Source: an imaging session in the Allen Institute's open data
# Quieted by fast gratings, set ringing by slow ones: interneurons in the visual cortex of a resting mouse

Inhibition in visual cortex is usually expected to grow with the stimulus. In this mouse most inhibitory neurons did the reverse. They were busiest in front of an empty grey screen or a very faint grating, and a strong, fast grating pushed three quarters of them down for as long as it lasted. Only about 7% were excited by it.

Strong, slow gratings did something else. They suppressed less, but on more than a third of presentations they tipped the inhibitory network into a short burst of rhythm at about 4.5 cycles per second. During a burst the cells that had been signalling the grating faded, and many of the suppressed cells came part of the way back. The rhythm never arose on its own during six minutes of grey.

## The cells and the experiment

Cortical interneurons fall into a few families. Parvalbumin (PV) cells inhibit the cell bodies of excitatory neurons. Somatostatin (SST) cells inhibit dendrites and also other interneurons. VIP cells mainly inhibit SST cells, and layer 1 has further types, including neurogliaform cells. Because these families inhibit one another, a stimulus can raise one kind of inhibition while removing another.

Here the fast calcium indicator jGCaMP8s was targeted to all of them at once, in a male mouse five and a half months old. Two-photon imaging followed 422 interneurons in primary visual cortex for an hour, at eight depths from 48 to 302 µm, roughly layers 1 to 3. Cells seen at two depths were counted once. Nothing in the recording identifies a cell's family, so every such label below is a guess.

The mouse had no task. It watched 1,092 drifting gratings, each lasting 2 s and followed by 1 s of grey, in eight directions. One kind of block varied contrast from 5 to 80% at a drift rate of 1 Hz. The other varied drift rate from 1 to 15 Hz at 80% contrast. Each ran twice, with six minutes of grey at half time, and on 26 occasions a blank replaced the grating. The mouse never ran, but it fidgeted on its wheel 9% of the time.

The logged grating times were 20 s early and have been realigned, and the identity of each grating was reconstructed from its logged number and the responses. Activity is given as ΔF/F, the percentage by which a cell's fluorescence exceeds its own low baseline. Zero need not mean silence.

## Most interneurons are suppressed by strong gratings

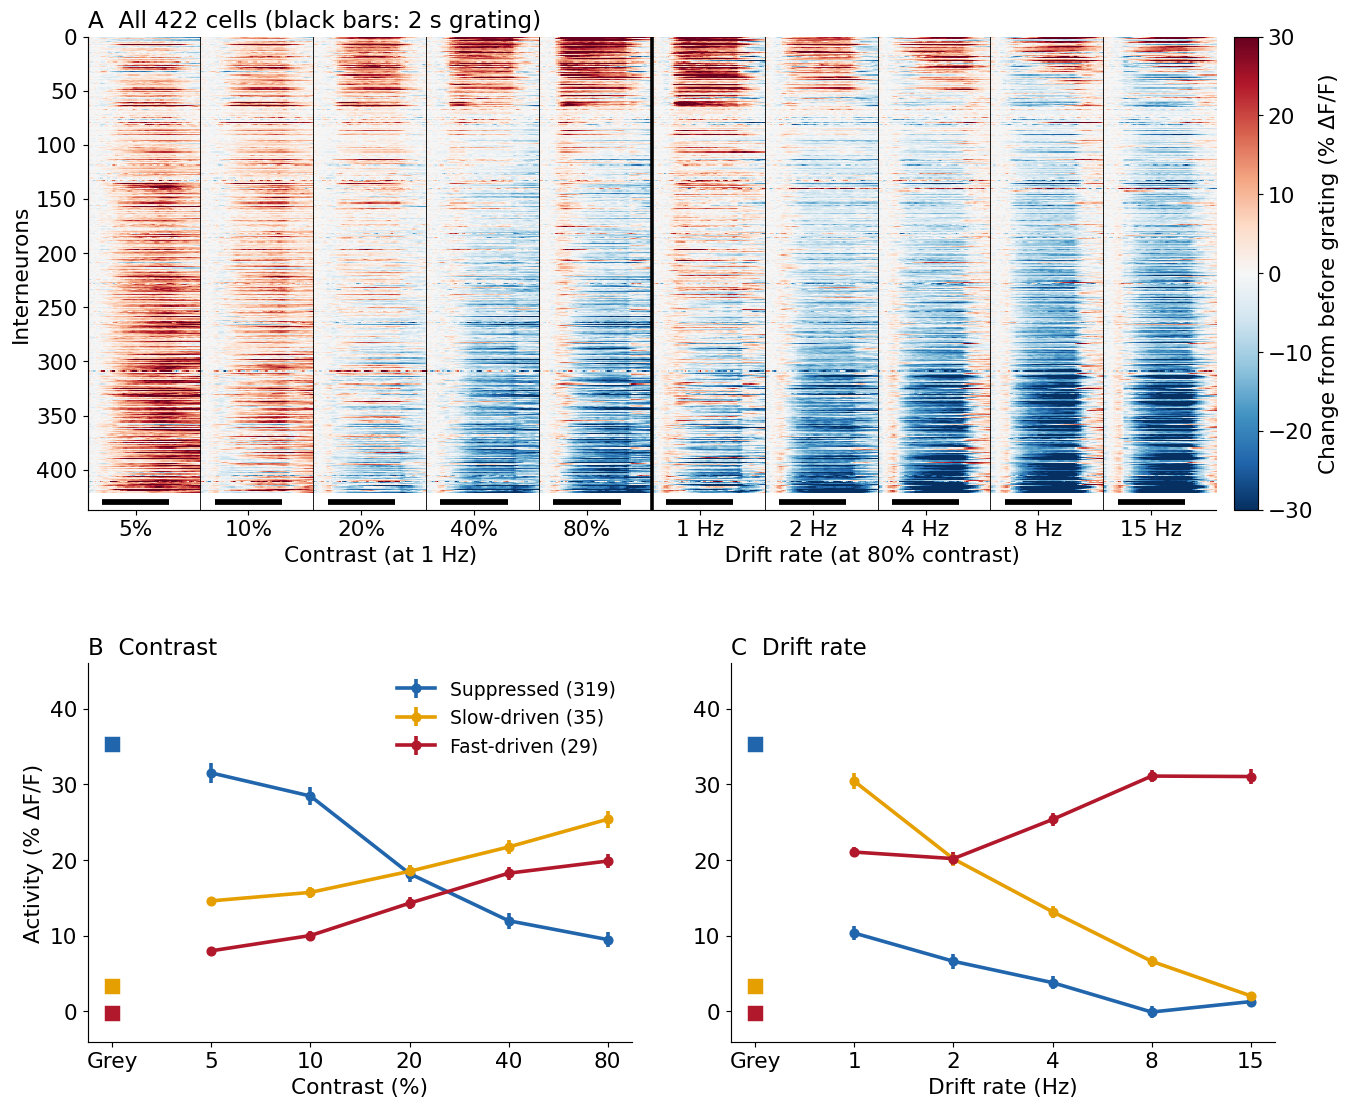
*A: responses in the second half of the session, with cells ordered by the first half. B, C: activity in the last second of the grating; squares show the long grey period.*

The population averaged 28% ΔF/F on grey, 12% late in a slow (1 Hz) high-contrast grating, and 4% late in a fast (8–15 Hz) one. A cell counts here as excited or suppressed if its activity in the grating's last second departed both from its preceding level and from its course on blank trials. Slow gratings excited 55 cells (13%) and suppressed 194 (46%). Fast gratings excited 29 (7%) and suppressed 317 (75%).

Three working groups follow. The 29 cells excited by fast gratings are "fast-driven", and 35 excited only by slow ones are "slow-driven". Another 319 were suppressed by one or both and excited by neither, and they were the majority at every depth. These cells stood at 35% on grey, lost half of that at 20% contrast, and fell to about 1% under fast gratings. Their high activity on grey was no passing rebound. It averaged 44% in the first minute and stayed between 30 and 36% for the next five. It was also dense, waxing and waning instead of arriving as rare isolated events.

The suppression was stable: of 302 cells suppressed by fast gratings in the first half of the session, 301 fell again in the second. It was as widespread when the wheel was still. It also survived in 269 cells after subtraction of the entire signal of the surrounding neuropil, the mesh of labelled axons and dendrites.

Other work has shown that VIP cells are suppressed by high contrast while SST cells are driven by it (Millman et al., 2020, eLife). But three quarters of all interneurons is too many to be VIP cells alone. A survey of molecularly identified cells found most families predominantly excited, using half-second gratings up to 60 degrees wide (Bugeon et al., 2022, Nature). Duration may explain part of the difference. Here 112 cells rose more in the first half second of a slow grating than they did on blanks, and only about half of them kept that up. Fast gratings produced such an early rise in only 14. A guess at the mechanism is that a sustained pattern, presumably filling the screen, quiets the local excitatory network on which most interneurons depend.

## The response to faint gratings is mostly recovery

At 5% contrast, 361 cells rose above their preceding level, which looks like a widespread preference for faint stimuli. The blanks argue against that. The suppressed cells rose by 13 percentage points during a 5% grating, and by the same 13 points when nothing was shown. Only 72 cells in the whole population clearly outdid their rise on blanks, though with so few blanks that is a lower bound.

The reason is that suppression wears off slowly. When a blank followed a grating, usually a slow one, the suppressed cells climbed from 9% at the grating's end to 12, 20, 27 and 33% over the next four seconds. The usual one-second gap therefore catches them far below their resting level, and a faint grating mainly lets them go on recovering.

Faint gratings were nonetheless seen. The two driven groups responded even at 5%. At 5–10% contrast, 279 suppressed cells depended on the direction of drift. The suppressed group as a whole rose by 15 points for one axis of motion, probably the horizontal, and by 8 for the other directions. VIP cells are known to favour faint front-to-back motion, though only weakly in stationary mice (Millman et al., 2020). Here the favoured axis held in both halves of the session, but the winning direction along it did not.

## A small, mostly deep group builds up under fast gratings

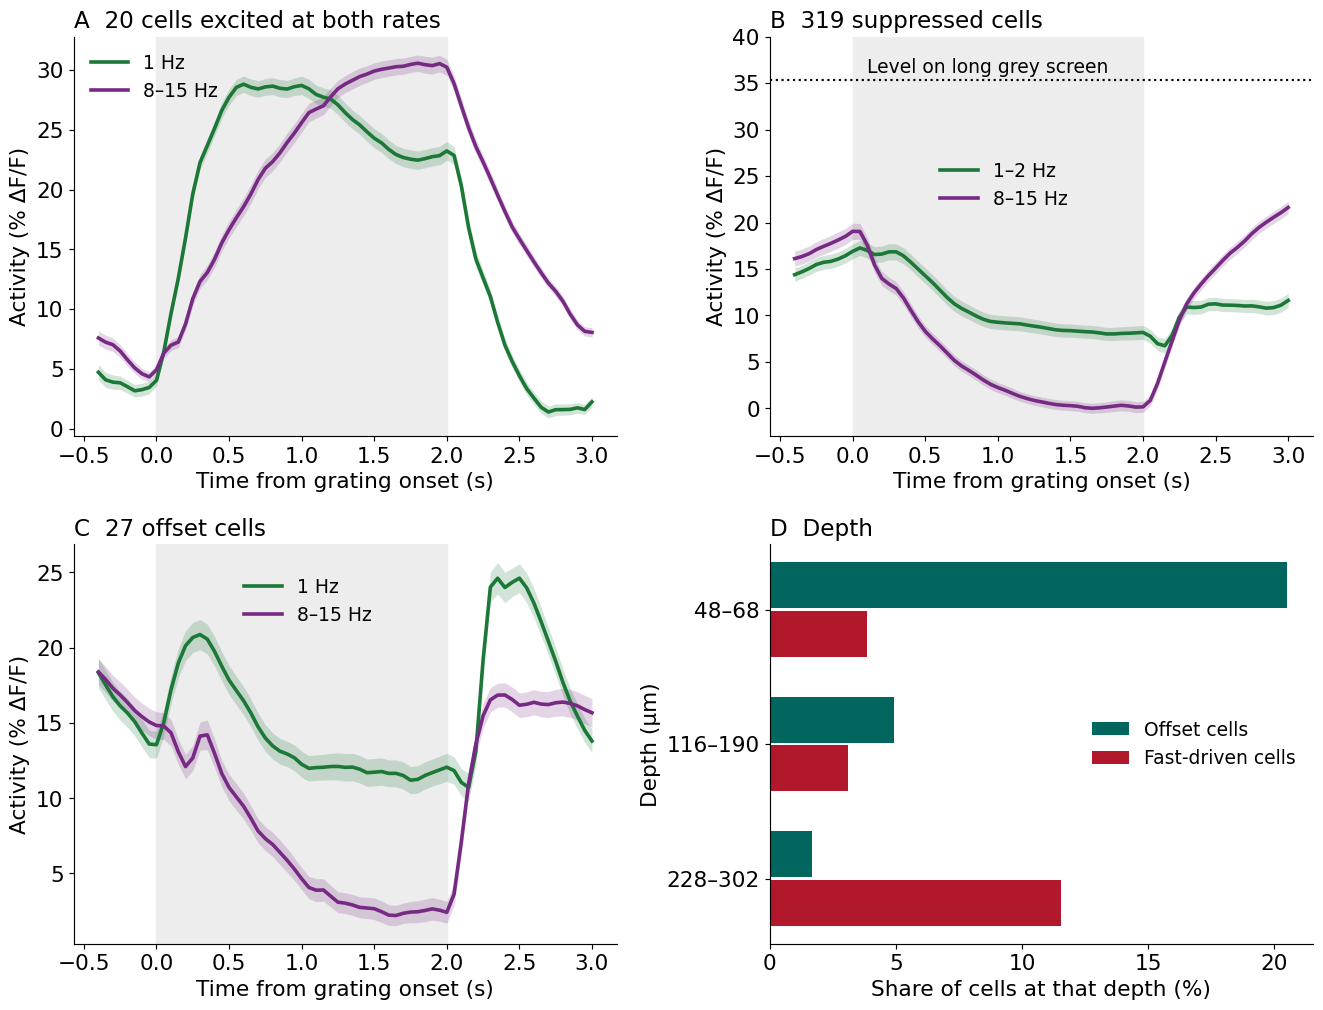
*Grey shading marks the grating; bands are standard errors across trials.*

Drift rate split the excited minority. From 1 Hz to 8–15 Hz the slow-driven cells dropped from 30% to 4%, and 12 cells switched from excitation to outright suppression. The fast-driven cells climbed from 21% to 31%. They were nearly inactive on grey, and 21 of the 29 lay at 228 µm or deeper. They made up 12% of the interneurons there, against 3% above. Their number ranges from about 10 to 40 with the amount of neuropil signal subtracted, but the deep bias persists. Both groups were broadly tuned for orientation: a slow grating at right angles to the best one still gave half to two thirds of the response.

Oddly, the faster stimulus gave the slower response. The 20 cells excited at both rates reached half their peak in a median of 0.25 s for slow gratings and about 0.6 s for fast ones, and every one of them was slower for the fast grating. The indicator cannot be the limit, because the same cells rose quickly at 1 Hz. Correcting for a dimming neuropil could mimic such a rise, but 16 of the 29 cells brightened with no correction at all, and the delay remained. Faint 1 Hz gratings gave a similar delay, so it may reflect a weak initial input rather than speed as such.

Low resting activity, growth with contrast and gradual recruitment all suggest SST cells, whose excitatory inputs are known to strengthen with repeated use. It is tempting to conclude that these few cells silence the rest. One observation goes against that. Across repeats of a fast grating in the still mouse, stronger activity in the fast-driven cells did not go with deeper suppression of the others (correlation 0.04). Shared input could hide such a link, but this session offers no evidence for it.

## Slow gratings leave the longer aftermath

Deeper suppression might be expected to take longer to lift. The opposite happened. At the end of a 1–2 Hz grating the suppressed cells stood at 8%, and nearly a second later they had reached only 11%. After a fast grating they started from zero and reached 20%. This crossover was general: 284 of the 319 cells were more active after fast gratings than after slow ones. It held in both halves of the session, in the still mouse, and on trials without a rhythmic burst.

Lingering inhibition from the fast-driven cells does not fit, because their signal outlasted fast gratings more than slow ones (13% against 3% at the end of the gap). A guess is that two processes are at work. Fast gratings hold the network down only while they are present, whereas slow ones also leave adaptation behind, in the thalamus or at its cortical synapses.

A few cells marked the ending itself. When a slow grating vanished, about 180 cells rebounded somewhat, but 27 "offset cells" overshot both their earlier level and their level on grey (6%). They jumped from 12% to 23% within half a second, and they also rose briefly when the grating appeared. Sixteen lay in the two most superficial planes, where they were 21% of the cells, compared with 3% deeper down. The same bias appeared in each half of the session. The overshoot is thus concentrated in layer 1, where feedback and higher-order thalamic axons arrive, and one of those inputs is a plausible source.

## Slow, strong gratings set off a 4.5 Hz rhythm

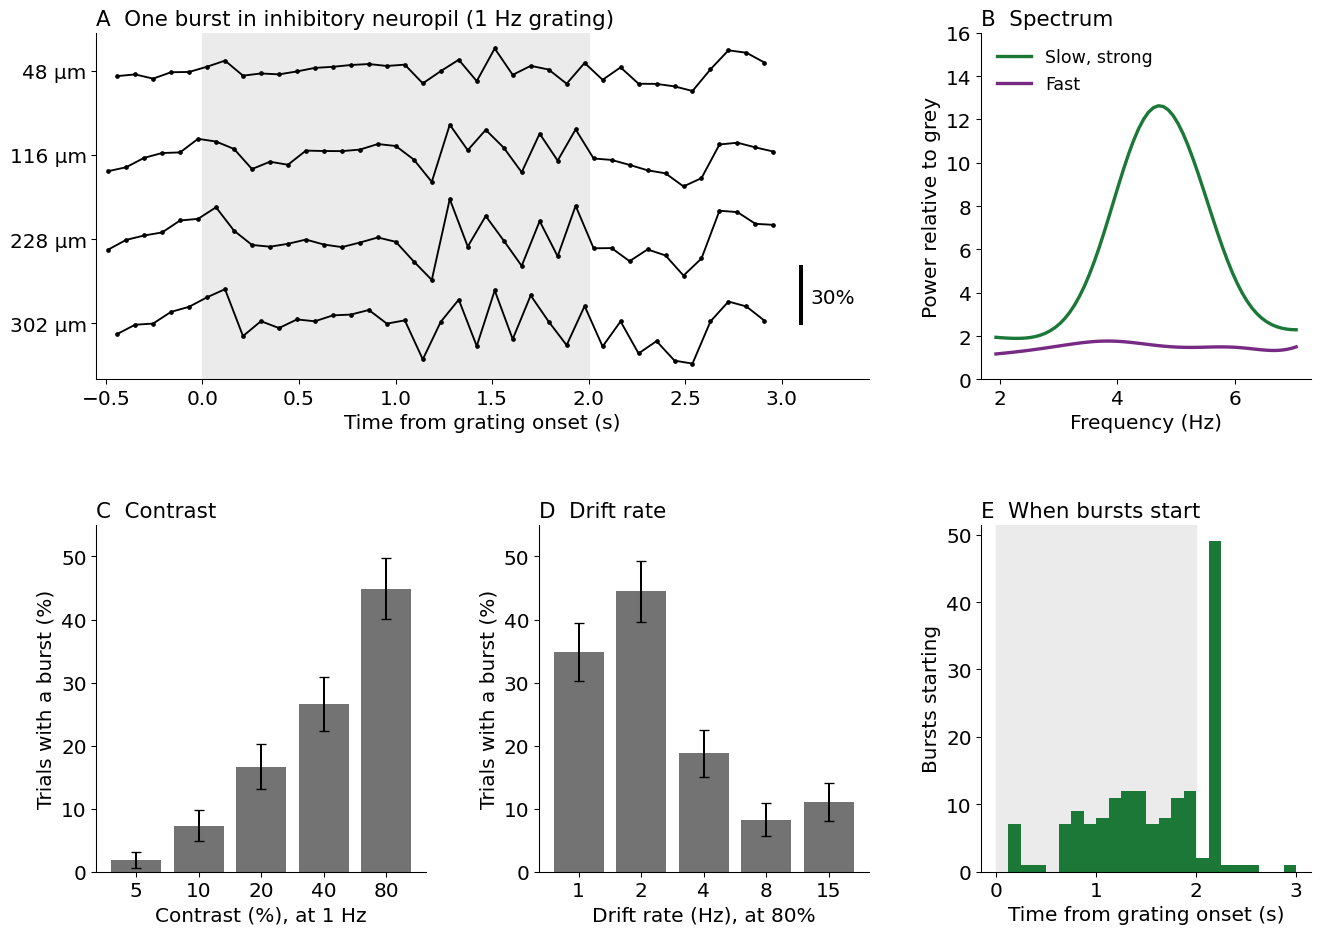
*A: a large burst at four depths. B: fluctuations in the grating's last second. C, D: error bars are standard errors. E: bursts on trials with slow, strong gratings.*

At times the inhibitory neuropil dipped and rebounded rhythmically through the whole imaged depth. There were about 240 such bursts, each with at least three successive dips well outside the fluctuations seen on grey. Their median frequency was 4.5 Hz, with half of all cycles between 3.9 and 5.0 Hz. The median burst lasted 0.6 s and the longest just over 2 s. The swing was about 11% of neuropil brightness at the top and 25% at the deepest level.

Bursts needed a stimulus. None occurred during the blanks or the six minutes of grey, where the rate during gratings would predict about 26. Their probability rose from 2% of trials at 5% contrast to 45% at 80%. Slow, strong gratings (1–2 Hz, 40–80% contrast) produced them on 37% of trials, and fast gratings on only 10%. Power between 3 and 6 Hz, which involves no counting of bursts, was about 7 times its grey level under the former and 1.6 times under the latter.

Direction mattered too. One direction, probably vertical motion, gave bursts on about two thirds of slow, strong trials, against 19–44% for the other seven, and it led in both halves of the session.

Bursts had two ways of starting. Of 168 on slow, strong trials, only 9 began in the first half second, and 104 emerged later in the grating. Another 51 began in a tight cluster, with their first dip a median of 0.17 s after the grating disappeared.

The rhythm belongs to the brain and not to the screen: it ran at about 4.5 Hz whether the grating drifted at 1 or 2 Hz. Brain movement is an unlikely source, because the wheel was almost always still and the cells brightened and dimmed together, whereas a shift in focus should brighten some and dim others. Cell bodies took part. In all, 342 followed the rhythm, and 235 still did with the entire neuropil signal subtracted.

This is very probably the 3–5 Hz oscillation that visual stimuli evoke in the membrane potential of mouse cortical neurons (Einstein et al., 2017, Journal of Neuroscience), a rhythm that has been tied to the loop between thalamus and cortex (Nestvogel and McCormick, 2022, Neuron). Similar oscillations grow as a stimulus becomes familiar over days (Gao et al., 2021, Journal of Neuroscience). Within this one hour they were no more common in the second half (35% of slow, strong trials) than in the first (39%). A guess is that thalamic cells fall into rebound firing when a strong drive adapts or stops, and that fast gratings seldom set up that condition.

## A burst changes which interneurons are active

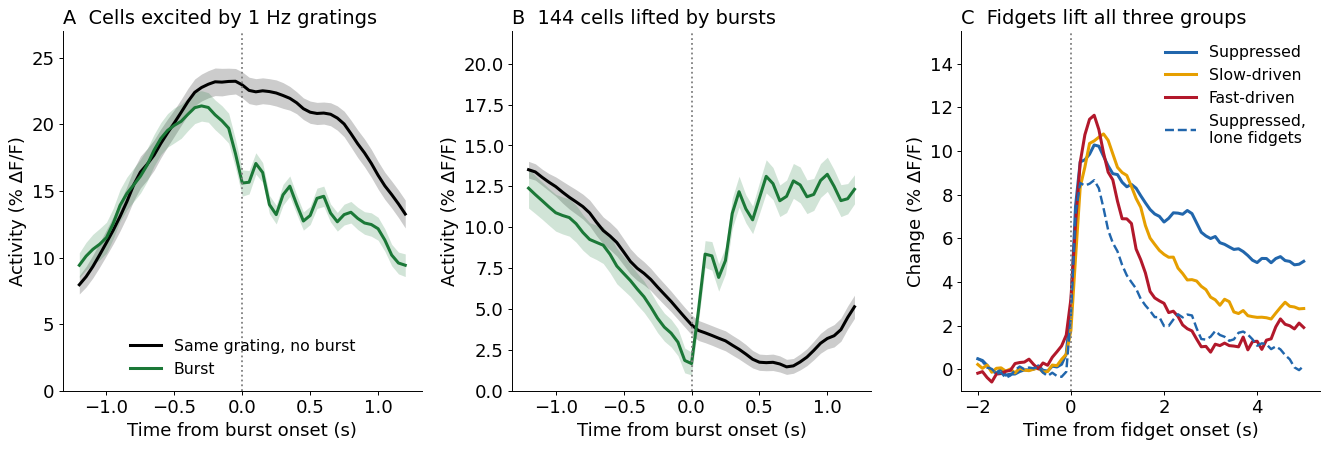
*A, B: bursts that began in mid-grating, against the same moment of the same grating without a burst, all with the mouse still. C: movement responses with the average visual response removed; lone fidgets had no further movement in the next few seconds.*

A burst was more than a ripple on top of the visual response. In 51 bursts that began in mid-grating, the cells excited by slow gratings dropped to 14%, while on matching trials without a burst they held 21%. They lost a third of their activity with the stimulus still on the screen. The fall was significant in more than half of these cells, although a few moved the other way.

At the same moment 144 cells, a third of the population, were lifted to 12% against 2% without a burst, about half their level on grey. Of these, 125 belonged to the suppressed group, and they climbed in steps with the first few cycles. Membership was consistent: of 101 cells lifted in the first half of the session, 98 moved the same way in the second. The lifted cells included most of the offset cells, which hints that the end of a grating and the rhythm call on the same input.

Gains and losses roughly cancelled. About 100 cells fell in all, half of them from the suppressed group, and the population averaged 7% with or without a burst.

Two presentations of one grating can therefore end with different interneurons active. This agrees with the report that the oscillation reduces visual responses (Einstein et al., 2017), and it shows that the reduction is not uniform among inhibitory cells. PV basket cells are known to be favoured in oscillating, resting states (Bugeon et al., 2022) and may be among those lifted. They could be driven by rhythmic thalamic volleys or released by the fading of the driven cells; the recording cannot separate the two.

## Fidgets lift nearly everything and rarely coincide with the rhythm

The mouse's movements were small, typically lasting 0.7 s, yet their effect was broad. Across 228 fidgets that followed stillness, 373 cells (88%) rose and only 13 fell. The average rise was 10 percentage points and was almost the same in the three groups that gratings drove apart. After a lone fidget it had mostly faded within two seconds. The longer tail in the suppressed cells came largely from bouts of repeated movement.

Movement shifted the level of activity without cancelling the visual effect. In the still mouse the suppressed cells stood at 27% under faint gratings and −3% under fast ones. In the moving mouse the figures were 47% and 12%. Nor does movement explain the grey-screen activity, for the mouse moved about half as much then as during the gratings.

Movement and the rhythm almost never coincided. The wheel was turning during 1% of burst time, against 13% of the matching moments on other trials. A brief surge of arousal, perhaps through acetylcholine or noradrenaline, could both excite the interneurons and pull the thalamus out of its rhythmic mode. No pupil measurement was available to test this, and Einstein et al. (2017) found their oscillation about equally often at high and low arousal.

## What one session can say

These results come from one patch of cortex in one sedentary mouse, and a running animal might well show more excitation and fewer bursts. Excitatory neurons were not recorded, and calcium in cell bodies is not a measure of the inhibition those neurons receive. Within these limits, four in five interneurons were most active on the grey screen or under the faintest gratings. Strong stimuli concentrated inhibitory activity in a minority, whose membership depended on drift rate and on whether the circuit had begun to ring.

